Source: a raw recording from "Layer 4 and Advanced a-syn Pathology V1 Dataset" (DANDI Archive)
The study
Alpha-synuclein preformed fibrils, which seed Lewy-like aggregates, were injected into mouse primary visual cortex (V1), and neuronal calcium was imaged there in vivo months later. The file does not say whether this mouse received fibrils or was a control.

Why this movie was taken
It is one of many recordings following V1 activity at an advanced stage, here 12 months after injection. A live Thy1-jRGECO1a mouse was imaged by two-photon microscopy during a run labelled DG, read as drifting gratings; stimulus times are not stored. jRGECO1a is a red calcium indicator in excitatory neurons; it brightens when they fire and does not label aggregates. Left: fluorescence. Right: the same field as dF/F against each pixel's 30th percentile, black 0% to white +48%; fine speckle is noise and embossed edges are tissue motion. The clip covers 59.6 s in 150 frames, about 0.4 s apart, from raw frames 216-815 of 1500 (10 Hz), four averaged per frame, rigidly aligned, and smoothed in time and space, so brief events are blurred. Bleaching is uncorrected. Spatial scale is not recorded; the view may be rotated or mirrored.

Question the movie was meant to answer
Which cells, if any, change in calcium signal during the run, when, and how are any changes distributed across the field?

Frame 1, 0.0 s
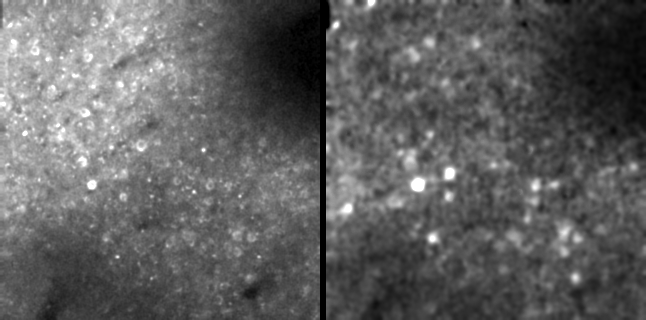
Excitatory neurons in the visual cortex of a live mouse carry jRGECO1a, which brightens when spikes open voltage-gated channels and calcium enters the soma. Many cell bodies appear as rings because the indicator fills the cytoplasm and is largely kept out of the nucleus; the haze between them is mostly neuropil, the mesh of dendrites and axons. Dark streaks and the large dim areas are probably blood vessels or their shadows, where signal is too weak to judge activity. In healthy V1, individual neurons prefer particular grating orientations, so a drifting grating normally recruits a scattered subset while inhibition restrains the rest. The dataset asks whether advanced alpha-synuclein pathology alters such activity, but this animal's treatment is unknown and aggregates are invisible here.

The population is already in an active state as the clip opens: the neuropil sits about 20% above its baseline, and some twenty scattered somata rise well above it. One soma is beyond the top of the dF/F scale, a compact neighbour is nearly as strong, and the rest are weaker. The strongest soma also exceeds the top of the raw display, which hides any ring, so its filled look need not mean indicator in the nucleus; nuclear filling was not seen in Thy1-jRGECO1a lines (PMC6181368). Whether a grating is driving these cells cannot be told.

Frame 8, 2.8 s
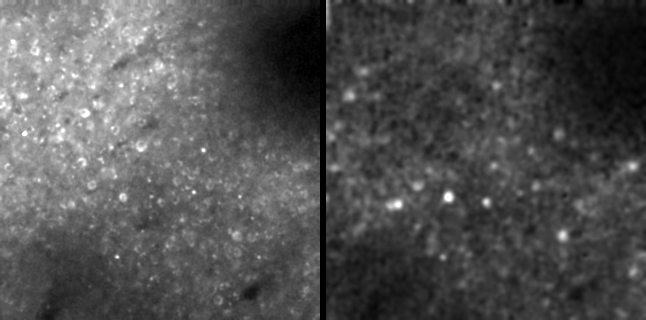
A large, scattered group of neurons is active together and then winds down, its members switching on and off at different moments. More than twenty somata stand out at 0.0-2.0 s, about half as many at 2.8 s. The brightest soma stays high until about 1.6 s, then falls almost to baseline by 2.8 s and looks like a ring again. Its compact neighbour fades sooner. A cell on its other side rises from 0.4 s and declines only near the end, and an elongated signal in the dimmer part of the field, perhaps two touching cells, peaks around 0.8-2.0 s. Another neuron close to the first, weakly active before, brightens abruptly at 2.8 s.

The decline fits firing slowing while pumps remove calcium and jRGECO1a releases it. The indicator itself halves in 0.11-0.18 s in Thy1 lines after gratings (PMC6181368), so falls lasting a second mostly reflect waning firing and the smoothing. These staggered, scattered responses could reflect differing grating preferences or spontaneous firing. Neuropil dims too, from about 22% at 0.8 s to 15%, as expected if shared synaptic input is falling; in-plane movement is too small to explain it.

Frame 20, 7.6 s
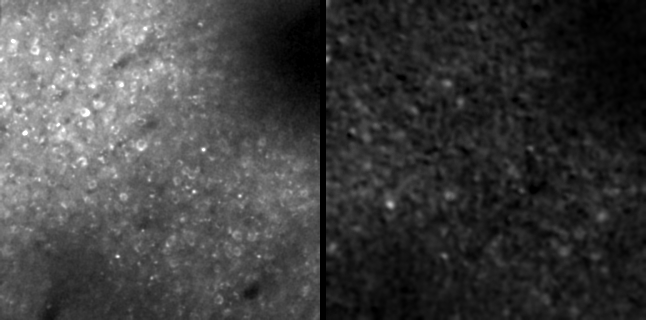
Firing keeps passing among a sparse set of neurons over a neuropil that stays raised, and now it also alternates between close neighbours. In the dimmer part of the field, three adjacent somata take overlapping turns: one already active at 2.8 s stays elevated to about 6.0 s, a second peaks near 4.0-4.4 s, fades and returns at 6.8 s, and a third is bright only around 5.2-6.0 s. In the nearly touching pair beside the former bright soma, one cell quietens as its partner peaks at 3.6 s; that partner fades, then rises again by 7.2-7.6 s. The strongest neuron at 2.8 s is near its surroundings by 3.6 s.

Neighbours with separate timing argue against one local wave. Mouse V1 largely intermingles orientation preferences, with weak local clustering (PMC4974656), so different inputs probably drive adjacent cells, though spontaneous firing would fit too.

Neuropil holds at about 14-17% until 6.8 s and then halves by 7.6 s, when most somata are dimmer as well. This is the start of a network lull. Embossed edges show slight movement, but the shift is well under a cell's width. Thin curved signals around 6.0 s might be dendrites, but are too faint to be sure.

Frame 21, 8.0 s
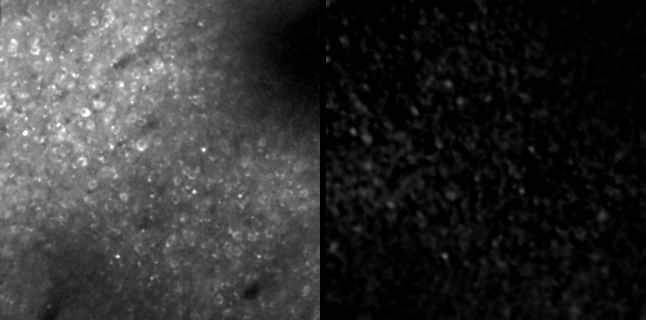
The active set is going quiet, and the whole field drops with it. The strongest soma at 7.6 s loses most of its dF/F within 0.4 s, falling by more than the surrounding haze. That cell has probably slowed or stopped firing while calcium is cleared. A handful of other somata, including two close together in the brightly labelled region, keep weak elevations, and no neuron takes over as a new strong responder.

The neuropil falls almost everywhere at once, from about 8% to its baseline level. Synchronous withdrawal of input, such as a stimulus ending or a cortical down-state, could cause this, extending the lull that began at 7.6 s. A focus shift or laser change is unlikely to be the main cause: rings stay as sharp as before, and compact bright spots do not lose contrast, although lower illumination would dim them with everything else. The shared fall is therefore probably a real loss of calcium signal in dendrites and axons, while the cell-specific fall shows one neuron leaving the active set.

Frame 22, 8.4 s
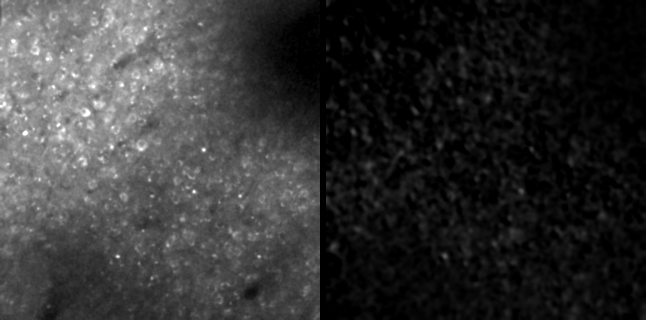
The population stays quiet, and the last weakly active neurons are winding down without replacements. Of the two close neighbours still elevated in the brightly labelled region, one loses most of its dF/F while the other fades less. A soma nearer the middle of the field also sinks towards the level of its surroundings. These falls fit calcium being cleared after firing has slowed, but they are small and near the noise. A few compact spots barely change, so the remaining signals are not all falling together.

The neuropil stays within a few percent of its baseline, so the drop at 8.0 s was not a single-frame flicker. A lasting lull in synaptic input is the likelier explanation: rings and vessel outlines keep their shape and sharpness, as they would not if the tissue had slipped out of focus. A thin curved line, faint at 8.0 s, is slightly clearer now. It could be a dendrite holding some calcium, but a vessel edge displaced by slight tissue movement is just as plausible, so I would not count it as activity.

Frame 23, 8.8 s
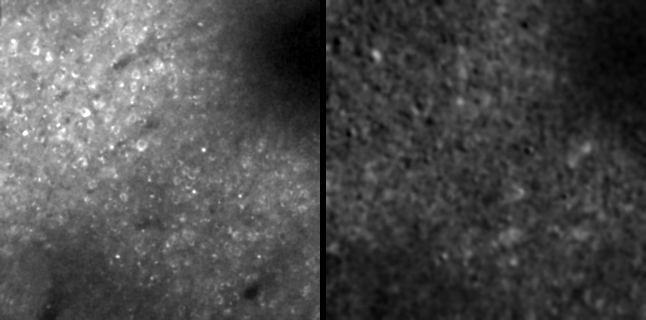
The network comes out of its lull: the neuropil rises together across the field within 0.4 s, and a few neurons rise further. A soma in the brightly labelled region, only faint at 8.4 s, brightens most clearly. A compact cell nearer the middle also strengthens, and two touching somata, or one elongated signal, appear beside the large shadowed area where little stood out before. Their gain above the haze suggests renewed spiking and calcium entry.

A shared rise in synaptic input, from a stimulus onset or a cortical up-state, could lift dendrites and axons everywhere while bringing only a few cells to threshold. Neuropil gains about 10% in bright and dim tissue alike; the largest shadow is too dark to judge. Compact bright spots do not gain contrast and outlines do not sharpen, so brighter illumination or recovered focus explains this poorly. In other recordings, V1 neuropil answers moving gratings more reliably than single cells do (PMC5519560). The thin curved line is no longer distinct, making sustained dendritic calcium less likely.

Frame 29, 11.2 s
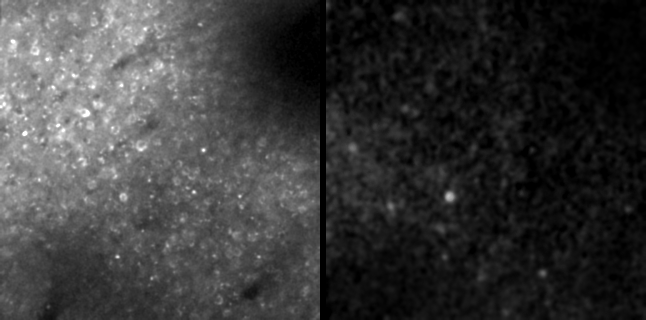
The network's active episode builds, passes between cells and ends within about two seconds. Neuropil dF/F peaks near 19% at 9.2 s, eases through 10.4 s, then sinks to about 5% by 11.2 s. The elongated signal beside the large shadow now resolves into two probable somata, one stronger, both peaking at 9.2 s. As they fade, a neighbour along the shadow's edge rises at 9.6 s, is strongest around 10.0-10.4 s and is nearly gone by 10.8 s. A soma in the brightly labelled region and one in the dimmer region also become active around 10.0-10.4 s, so recruitment is staggered within the shared rise.

At 11.2 s one soma, barely visible as a ring at 10.8 s, brightens sharply while the haze still falls. It is the neuron that burst at 2.8 s, and again it fires as the population is going down. Its raw fluorescence rises too, so this cell probably fired a second burst. A neuron preferring stimulus offset, or one released from inhibition, would behave this way. A grating-driven volley or a cortical up-state could produce the broader episode.

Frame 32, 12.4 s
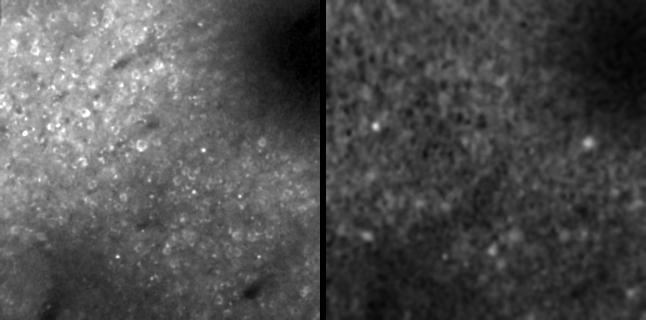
The network passes through a shallow lull and into another shared rise, with different neurons active in each. The soma that burst at 11.2 s peaks at 11.6 s together with two distant cells, one of them the pair member active at 7.6 s, so a small scattered set fires while neuropil is low. All three weaken from 12.0 s, and by 12.4 s the first is again a dim ring in raw fluorescence as calcium is cleared. Meanwhile a neuron at the edge of the large shadow begins to brighten at 11.6 s, and a compact cell in the brightly labelled region follows. Both are strong at 12.0 s and stay high at 12.4 s, when a weaker soma in the dimmer region joins.

The neuropil climbs from about 7% at 11.6 s to 14% at 12.4 s. This slower build-up, compared with the jump at 8.8 s, fits growing synaptic input, from a grating or a spontaneous up-state. The responders differ in timing and lie far apart, so no travelling wave is evident.

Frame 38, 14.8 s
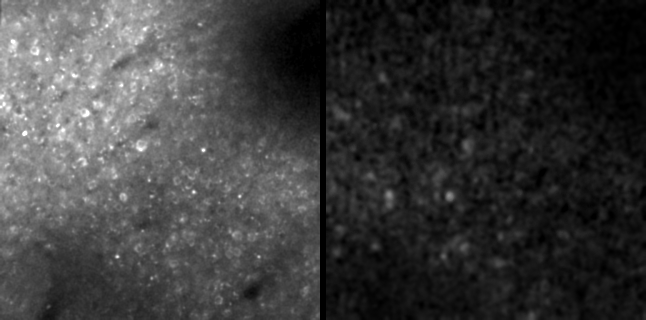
The shared episode peaks and then collapses, while the active cells keep changing. At 12.8 s the neuron beside the large shadow loses nearly all its signal. A soma in the upper field switches on, stays strong at 13.2 s and is gone by 13.6 s. The compact cell in the brightly labelled region instead fades gradually until about 14.4 s, too slowly for calcium clearance alone, so it probably kept firing at a falling rate. A neighbour rises as it wanes, and two somata in the dimmer region follow around 14.0 s.

Neuropil is highest, near 16%, at 12.8 s, eases, then drops across the field to about 6% at 14.8 s and is still falling. One soma appears during that drop and brightens in raw fluorescence too. It is the neuron that fired at 2.8 and 11.2-11.6 s, so it repeatedly becomes active as the population declines. Another, active since 14.4 s, persists.

Falls under way at 7.6, 10.8 and 14.8 s are roughly evenly spaced, hinting at repeated gratings, but three cycles cannot exclude spontaneous up-states.

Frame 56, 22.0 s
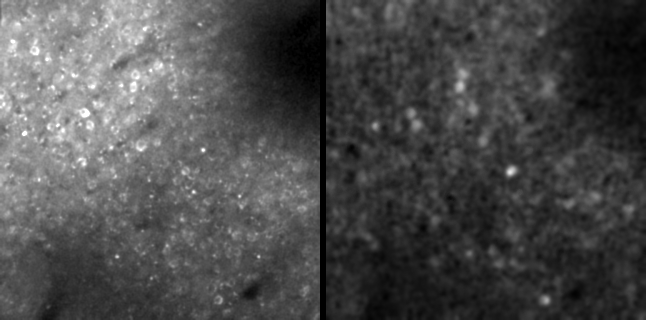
The network passes through two more deep lulls and ends in its broadest recruitment since the opening seconds, though with far fewer strong somata than then. Neuropil sinks to baseline at 16.0-16.4 s, is raised by 17.2-18.4 s, bottoms again at 20.0-20.4 s and reaches about 13% at 22.0 s. Lulls near 8, 11, 16 and 20 s give a period of about 4 s, as a repeated stimulus would, though spontaneous up-states remain possible.

Some neurons participate repeatedly. A compact cell in the brightly labelled region is active at 17.2, 18.4, 20.8 and 22.0 s but faint at 19.6 s; a nearby large soma responds at 17.2 s and again at 22.0 s among several upper-field cells, while the strongest responder lies apart. Such recurrence suggests shared input returning, with different partners each time.

One soma does the opposite, peaking at 15.2 and 19.2 s and weak in the raised phases. It is the cell that fired at 2.8 and 11.6 s, and a distant neuron rises with it each time. Both brighten in raw fluorescence as neuropil falls, so they probably fire in response to stimulus offset or release from inhibition.

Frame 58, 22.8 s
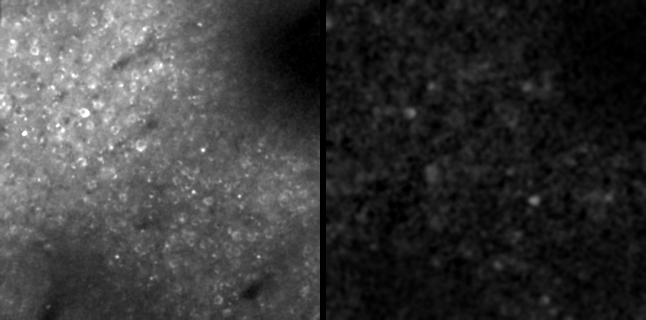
The broad recruitment breaks up and the network falls into another lull. At 22.4 s, while the neuropil is still raised, the strongest soma and the upper-field pair already lose much of their dF/F, consistent with calcium clearance after their firing slows. In the nearly touching pair in the brightly labelled region, one cell brightens as its partner fades, and a soma in the middle of the field appears. This handover precedes the main drop, so neighbouring cells again seem to fire separately.

By 22.8 s the neuropil falls across the field, from about 12% to 5%. The swapped-in pair member and the mid-field soma stay elevated, though weaker or unchanged, and a few faint cells persist. In raw fluorescence the rings and vessel-like shadows keep their places and shapes, so the tissue has not visibly shifted in depth. A shared loss of synaptic input, about 4 s after the fall that began near 18.8 s, is the more likely cause, whether a grating ended or an up-state collapsed.

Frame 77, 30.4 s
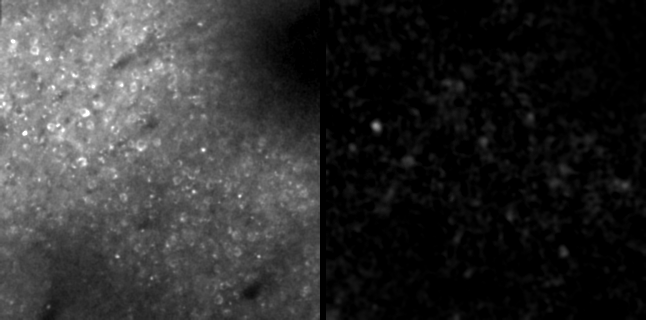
The network drops into two more deep lulls, near 24.0 and 28.0 s, and between them a few neurons fire rather than the broad group seen at 22.0 s. The pair member still active at 22.8 s is silent at 24.0 s, nearly tops the dF/F scale at 25.2 s and is near baseline by 26.4 s, which fits a burst followed by calcium clearance. A compact neighbour is active at 25.2 s, weaker at 26.4 s, lost at 28.0 s and strong again at 29.2-30.4 s, while other cells join only briefly.

Two neurons again fire against the population. The pair member that fired at 7.6, 11.6, 15.2 and 19.2 s brightens at 27.2 s while the haze is falling. Its usual partner stays faintly visible in the 28.0 s lull and peaks at 28.8 s, ahead of the general recovery.

Neuropil reaches about 6% at 24.8-26.8 s but only 3% after 28.0 s. Lulls recurring about every 4 s since 16.0 s strengthen the case for a periodic drive such as gratings. Rings remain clear at 30.4 s, so the weaker recovery probably reflects less shared input, with slow bleaching possible.

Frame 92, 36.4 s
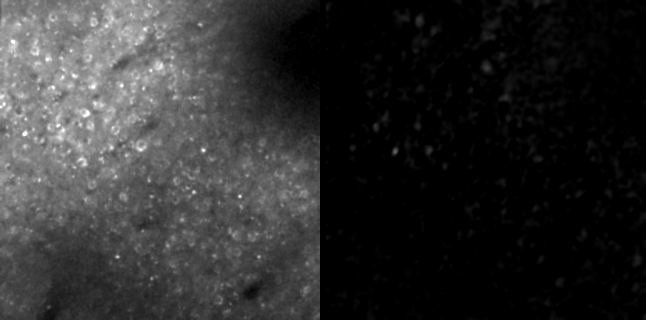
The network recovers only weakly, passes activity through changing neurons, then falls silent apart from two cells. Neuropil stays near 2-4% from 30.8 to 34.4 s, with a shallow dip at 32.8 s, well below earlier raised phases. The compact soma in the brightly labelled region strengthens to 30.8 s with several neighbours, then is lost by 32.4 s as a different soma becomes strongest. By 33.6 s recruitment is broader, reaching the dimmer region, and one participant intensifies at 34.4 s.

At 35.2 s the neuropil drops below baseline, yet one soma elevated since 33.6 s persists and another, faint at 34.4 s, brightens in raw fluorescence too. The second is the neuron that fired during earlier falls at 11.2, 15.2 and 19.2 s, so it appears tied to the declining phase rather than merely escaping this lull.

Both are lost by 36.4 s, when the lull is just ending and only faint spots remain. The deep lull near 36 s comes about 8 s after the one at 28 s, and the dip at 32.8 s falls roughly midway, so the four-second rhythm continues, but with one weak cycle.

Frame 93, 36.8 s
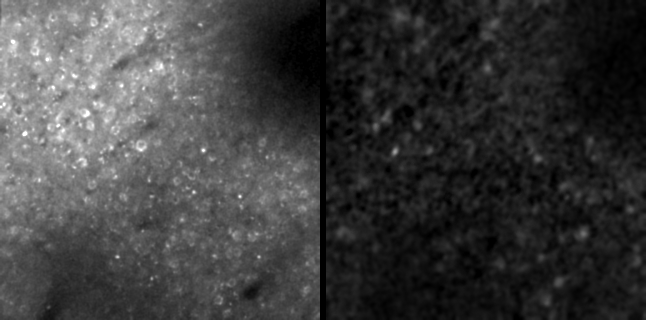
The network starts to leave its lull, with the shared neuropil signal returning before any strong somatic firing. Within 0.4 s the haze climbs from just below baseline to about 7% above it almost everywhere. As at 8.8 s, a synchronous return of synaptic input could lift dendrites and axons while leaving most cells below threshold.

Selective recruitment is weak this time. The compact soma that was still faintly visible at 36.4 s brightens by little more than its surroundings, and two nearby somata lose contrast against the rising haze. A few somata in the dimmer region emerge, so they may be starting to fire, but their gains are small. Several patches in the brightly labelled region stay at or below baseline.

Rings are no sharper than during the lull, and compact bright spots keep the same contrast, so tissue settling back into focus is a poor explanation. The rise is more likely real neuropil calcium, from input arriving at many fine processes, than a change in imaging. With no strong responder yet, renewed spiking of the labelled somata remains tentative.

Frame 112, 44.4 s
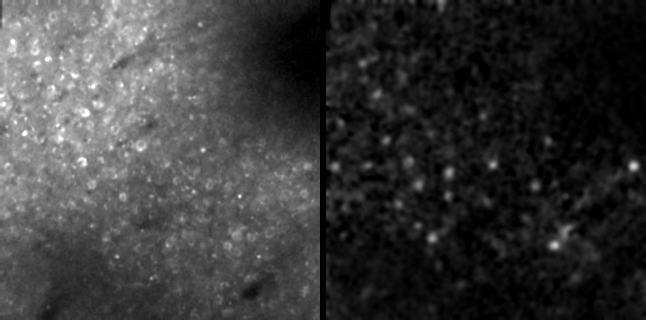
The network falls back into a deeper lull and then reactivates the large group of neurons seen at the start. The rise at 36.8 s was only a brief rebound: neuropil is near baseline at 37.6-38.8 s and about 6% below it at 40.0 s. One compact soma in the brightly labelled region becomes active at 40.0 s, in the depth of this lull, and is strong by 40.4-40.8 s, ahead of the shared recovery.

By 42.0 s neuropil is slightly raised and a mid-field soma leads. At 43.2 s two close neighbours join it at or above the top of the dF/F scale, with about twenty active cells across the field. These include the brightest soma of 0.0 s, its compact neighbour and the nearby cell that burst at 2.8 s: some twenty of about 35 participants also fired in the opening seconds, four times the overlap expected by chance. A group returning after about 43 s suggests the same input recurring, perhaps the same grating, or a strongly interconnected ensemble reactivating on its own. Neuropil stays only 4-6% raised throughout, so selective drive outweighs general excitation.

By 44.4 s the trio has mostly faded, consistent with calcium clearance, while an elongated signal in the dimmer region and a distant soma become strongest.

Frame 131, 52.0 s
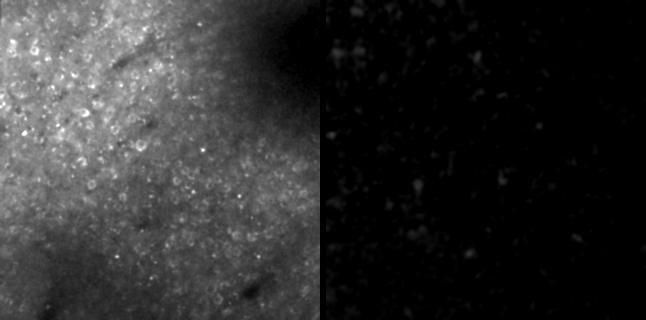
The network runs down after its clustered recruitment, falls into its deepest lull so far, and recovers only weakly. At 45.6 s the mid-field soma that led at 42.0 s fires again and becomes strongest, and two separate somata in the dimmer region light up while the earlier elongated signal is lost. By 46.8 s these have faded and different upper-field cells lead, consistent with calcium clearance and another handover. A row of weak patches there is more likely scan-line movement than cells.

At 48.0 s almost every soma and the neuropil fall below baseline, by about 9%, yet rings stay clear in raw fluorescence. Compact bright spots keep their contrast, which lower illumination would have reduced too. Synaptic withdrawal across the field is therefore the better reading, with silent fine processes darkening the haze everywhere.

Firing resumes at 48.8 s with one of the dimmer-region cells from 45.6 s, followed by a distant soma that leads by 49.6 s. The first cell strengthens again at 50.8-51.2 s, then nearly disappears by 52.0 s as the haze sinks again, so its repeated activity suggests recurring input.

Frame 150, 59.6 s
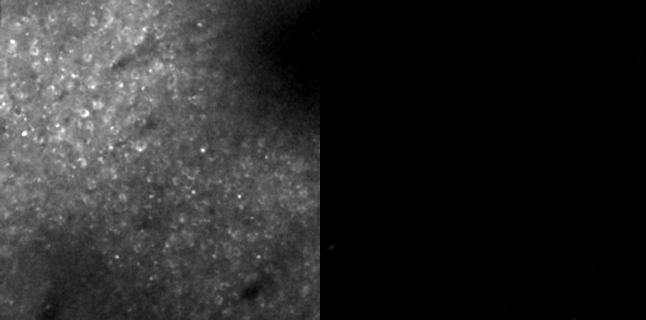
The network goes through two more deep lulls, at 56.0 and 59.6 s, with sparse, changing groups of neurons firing between them. At 52.8-53.2 s neuropil is raised by 5-6% and one mid-field soma saturates, brightening as a ring in raw fluorescence. It is the brightest cell of 0.0 s, also active near 43.6 s, but now without most of its former partners. By 54.4 s it has faded, fitting calcium clearance, and a soma in the dimmer region peaks instead. That cell is active again, more weakly, at 57.2 s, as is a large soma in the brightly labelled region that was elevated at 53.6-54.4 s. Their return after the lull suggests recurring input. By 58.4 s weak signals have moved to other dimmer-region cells.

Lulls near 48, 52, 56 and 59.6 s continue the four-second rhythm, strengthening the case for repeated gratings, though stimulus times are missing. At 59.6 s neuropil is about 10% below baseline; rings remain recognisable, but a small imaging or bleaching contribution to this last fall cannot be excluded.

Overall, activity is sparse, staggered and scattered, with repeat responders and one large returning group; pathology cannot be inferred.

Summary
Excitatory neurons in V1 fire when synaptic input outweighs inhibition. Calcium then enters and brightens jRGECO1a, and the signal fades as calcium is cleared. Here, small, changing groups of neurons took turns on top of a shared neuropil rhythm. At 0.0-2.0 s more than twenty somata were active together over neuropil raised by about 20%; most were quiet by 3.6 s. Neuropil then alternated between raised phases and lulls about every 4 s, with weak cycles near 32 s and no lull at 44 s, and its level declined over the minute. Much of the opening group fired again at 42-46 s: some twenty of about 35 participants were shared, four times chance. A smaller broad recruitment came near 22 s. Some cells fired in several raised phases, while at least two fired as neuropil fell, as at 11.6, 15.2 and 19.2 s. Compact bright spots and tissue outlines stayed steady through most lulls, so focus, movement or laser changes are not the main cause. Black means at or below each pixel's 30th percentile, so it does not prove silence.

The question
Largely answered for which cells and when. Individual neurons clearly change: a saturated soma at 0.0 s has returned to its surroundings by 8.4 s and fires again near 43.6 and 53 s, single somata stand out at 14.8 s, and neighbours peak separately at 2.8-7.6 s. Responders are sparse and scattered through brightly and dimly labelled regions, with one large group at the start and again at 43.2 s, and no travelling wave evident. Neuropil changes are field-wide and probably real calcium signals. Missing stimulus times prevent assigning responses to particular gratings, smoothing limits timing, and unknown treatment means pathology cannot be judged.

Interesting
1. Neuropil lulls recur about every 4.0 s. The same rhythm is clear in two other animals' gratings runs, weak in another run of this mouse, absent in one further gratings run and absent in this mouse's spontaneous run. I am confident of the recurrence and fairly confident that the stimulus drives it. Stimulus and locomotion logs would settle it.

2. The opening group returns about 43 s later, from the same compact cells to the same distant ones. The same grating coming round again would explain this; so would an ensemble reactivating by itself, since a few cells also recur together in the spontaneous run. I am confident of the repeat and unsure of its cause. Aligning it to stimulus identity over the full recording would test it.

3. Two neurons, far apart, fire together as neuropil falls, at 11.6, 15.2 and 19.2 s; one also does so at 35.2 s and the other at 27.2 s. They may respond to stimulus offset or escape shared inhibition. Confidence is moderate, because both rise in raw fluorescence. Averages aligned to stimulus offset would test it.

4. Several compact bright spots persist in raw fluorescence from 0.0 to 59.6 s with little matching dF/F. jRGECO1a accumulated in lysosomes is the likeliest explanation: such puncta respond weakly to calcium (PMC4846379) and occur in Thy1-jRGECO1a mice (PMC6181368). Lipofuscin remains possible at this age. Lysosomal and alpha-synuclein staining of the same tissue would test it.

